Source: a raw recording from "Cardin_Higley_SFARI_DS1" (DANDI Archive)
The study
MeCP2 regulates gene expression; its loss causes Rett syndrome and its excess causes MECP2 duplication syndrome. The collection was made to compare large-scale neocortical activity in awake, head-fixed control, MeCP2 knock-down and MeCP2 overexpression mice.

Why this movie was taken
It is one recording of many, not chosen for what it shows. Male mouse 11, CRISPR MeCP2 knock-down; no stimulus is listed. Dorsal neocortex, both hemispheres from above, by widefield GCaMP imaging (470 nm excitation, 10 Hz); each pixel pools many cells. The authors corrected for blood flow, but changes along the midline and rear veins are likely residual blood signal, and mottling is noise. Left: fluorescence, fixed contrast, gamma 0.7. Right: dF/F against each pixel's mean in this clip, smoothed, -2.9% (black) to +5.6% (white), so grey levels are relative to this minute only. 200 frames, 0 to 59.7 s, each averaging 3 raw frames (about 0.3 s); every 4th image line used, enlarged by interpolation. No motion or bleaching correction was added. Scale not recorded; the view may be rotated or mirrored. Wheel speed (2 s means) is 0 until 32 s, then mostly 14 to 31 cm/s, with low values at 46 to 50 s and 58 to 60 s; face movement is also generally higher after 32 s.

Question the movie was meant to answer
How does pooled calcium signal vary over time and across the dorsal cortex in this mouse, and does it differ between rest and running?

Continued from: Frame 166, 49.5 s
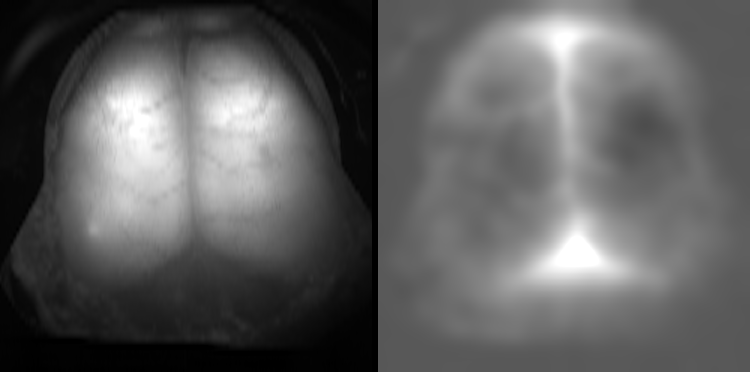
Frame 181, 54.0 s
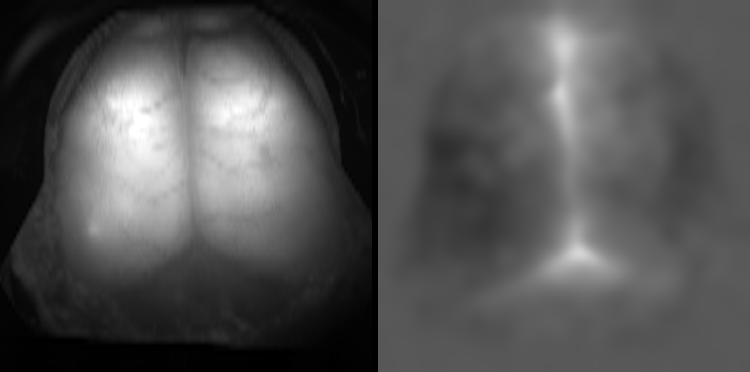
The probable limb somatosensory areas regain their lead as the wheel record returns to running speeds, repeating the link between running and their activity after the deep low. First the whole cortex peaks at 49.8 to 50.1 s, about 2% above its mean, with one limb patch near 2.9% and the other catching up 0.3 s later. As the broad rise fades, both patches stay near 2% at 50.4 s, and by 51.6 s they stand out from lower posterior and lateral cortex, with the lead changing hemisphere. Renewed paw touch, proprioception and motor-related input would explain this. The rise is weaker than at 33.0 to 33.6 s, perhaps because arousal was already high or the circuits had adapted.

The patches weaken by 52.5 s and partly return by 53.1 to 53.4 s, so drive is again intermittent. By 54.0 s lateral and posterior cortex is low, much more in one hemisphere, while limb cortex stays nearer its mean. Lost shared sensory drive could do this, as could delayed vasodilation.

The rear confluence drops at 50.4 s, saturates from 51.9 to 53.4 s and is lower but still raised at 54.0 s, without matching the patches. The middle of the sinus follows them more closely, so a blood contribution near the midline remains possible.

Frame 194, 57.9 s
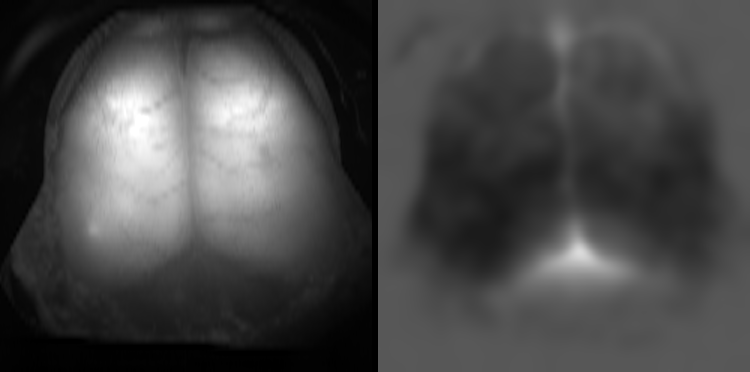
The cortex fluctuates below or near its mean for about three seconds while the wheel averages still indicate running, then drops into a deep bilateral low as the record slows. By 54.3 to 54.6 s the low spans lateral and mid-length cortex of both hemispheres, and the probable limb somatosensory areas lose their lead. Frontal cortex partly recovers at 55.2 to 55.5 s, a broad low returns by 56.7 s, and at 57.3 s one hemisphere's frontal and limb cortex rises modestly while the other's posterolateral cortex stays low. Running alone therefore does not sustain limb-area activity.

By 57.9 s lateral, parietal and posterior cortex are lowest, with frontal and limb cortex less so. This differs from the limb-centred low at 47.7 s, so withdrawn paw input is not enough; falling arousal or visual drive could add to it.

The rear confluence stays strongly raised at 57.6 to 57.9 s as the frontal sinus fades, repeating the earlier see-saw. With no measurable sideways shift of the surface vessels, a venous shift is likelier than brain displacement and probably exaggerates so fast a fall.

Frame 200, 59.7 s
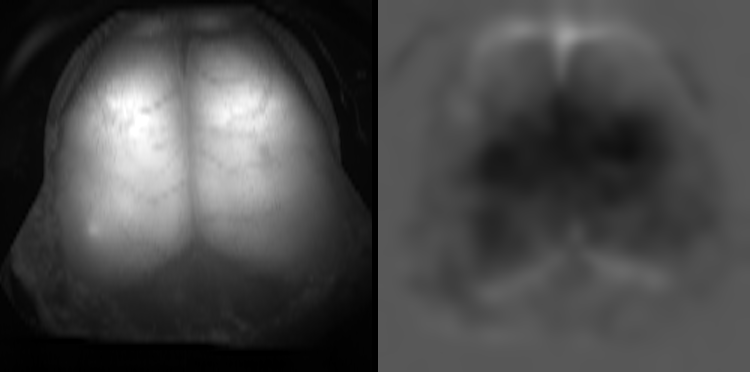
The low moves inward from lateral and posterior cortex to the probable limb somatosensory areas as the wheel record stays low, repeating the limb-centred fall of 47.7 s in a shallower form. Lateral and posterior cortex partly recover by 58.8 s, when both hemispheres are more evenly low. Medial mid-length cortex deepens at 59.1 s, and by 59.4 to 59.7 s paired limb patches, at about -1.8%, are among the lowest areas, while frontal and lateral cortex are nearer their mean. Withdrawal of paw touch, proprioception and motor-related drive probably contributes, now seen at both slowdowns, so the 57.9 s low was a separate, earlier phase.

The limb areas were near their mean just before both falls, so strong recent activity of their own is not needed to explain either, and delayed vasodilation evoked by it is a weak explanation. Still, the low crosses the midline, the middle of the sinus darkens with it, and the rear confluence loses its excess by 58.8 s, so blood signal remains likely to add.

Across this minute, running brings larger limb-area swings around a higher average (about 1.4% against -0.7% at rest) rather than a sustained high; one knock-down mouse cannot show whether MeCP2 loss shapes them.

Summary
The dorsal cortex works as linked bilateral networks: thalamic, callosal and neuromodulatory inputs probably synchronise regions, and GCaMP reports their pooled spiking and synaptic calcium. At rest (0 to 32 s), activity was mostly low but not quiet. Paired mid-length patches, probably limb somatosensory cortex, were often low but joined some rises. Posterior (9.0 s) and anterolateral frontal (10.8 s) bursts, a cortex-wide low (14.7 s), a more even level (24.3 s) and a broad rise (27.3 to 28.8 s) came and went. Around running onset the cortex rose broadly, and the limb patches led at 33.0 to 33.6 s, probably through paw touch, proprioception, motor-related input and arousal. They decayed gradually to about half their display-limited peak at 35.7 s, still above any resting level, and surged again at 37.2 s. Later running alternated limb-area rises (42.6, 49.8 to 51.6 s) with lateral and posterior lows (39.9, 44.4, 57.9 s). The limb areas fell deeply near both slowdowns (47.7, 59.7 s). Residual blood signal probably exaggerated many of these changes; the surface vessels show no measurable sideways movement of the brain.

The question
The movie answers this partly. Pooled signal varies within 0.3 s to several seconds, usually in both hemispheres but with unequal strength. Rest and running differ most in the limb patches, which average about -0.7% with the wheel still and 1.4% while running, whereas lateral cortex barely differs. Running does not hold the signal high, however, as 44.4 s shows, and rest includes comparatively even or raised periods (24.3, 28.8 s). After 39 s the running average of the limb areas is only about 0.4%, so much of the difference comes from the onset and its second surge. There is one main onset, wheel speed is averaged over 2 s, and the middle of the sinus rises and falls almost exactly with the limb areas, so neuronal and vascular shares remain unresolved. In another recording a control mouse's cortex and sinuses also brighten when it runs, so that broad change is not specific to the knock-down; nothing here can be attributed to reduced MeCP2.

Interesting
Limb cortex at 47.7 s falls below every moment of the initial rest, and at 59.7 s below most of it. A second recording of this mouse repeats a deep limb-area low when the wheel stops, easing over several seconds. This could mean inhibition or adaptation after running, beyond lost paw input, or a returning blood volume. My confidence is moderate to high for the pattern and low for the cause. Aligning many stops to unaveraged wheel speed, with two-photon imaging of excitatory and inhibitory cells, would test it.

Lateral and posterior cortex dip while limb cortex is relatively spared (44.4 s, also 39.9 and 57.9 s). In other mice, voltage imaging shows limb sensorimotor cortex depolarized throughout running but whisker and lateral visual cortex hyperpolarized (PMC5883328), so this may be a real regional effect of running. Confidence is moderate; pupil and whisker tracking, and recordings in darkness, would help.

The superior sagittal sinus shifts from a deficit at rest to an excess around running onset, and its ends later see-saw. In other work, haemoglobin in veins draining to this sinus falls early in running (PMC11931294), which would brighten the signal; pressure during exertion or slight out-of-plane tilt could add. I am confident of the change and moderately confident of a venous cause. Isosbestic and reflectance channels and calcium-insensitive GFP mice could test this.

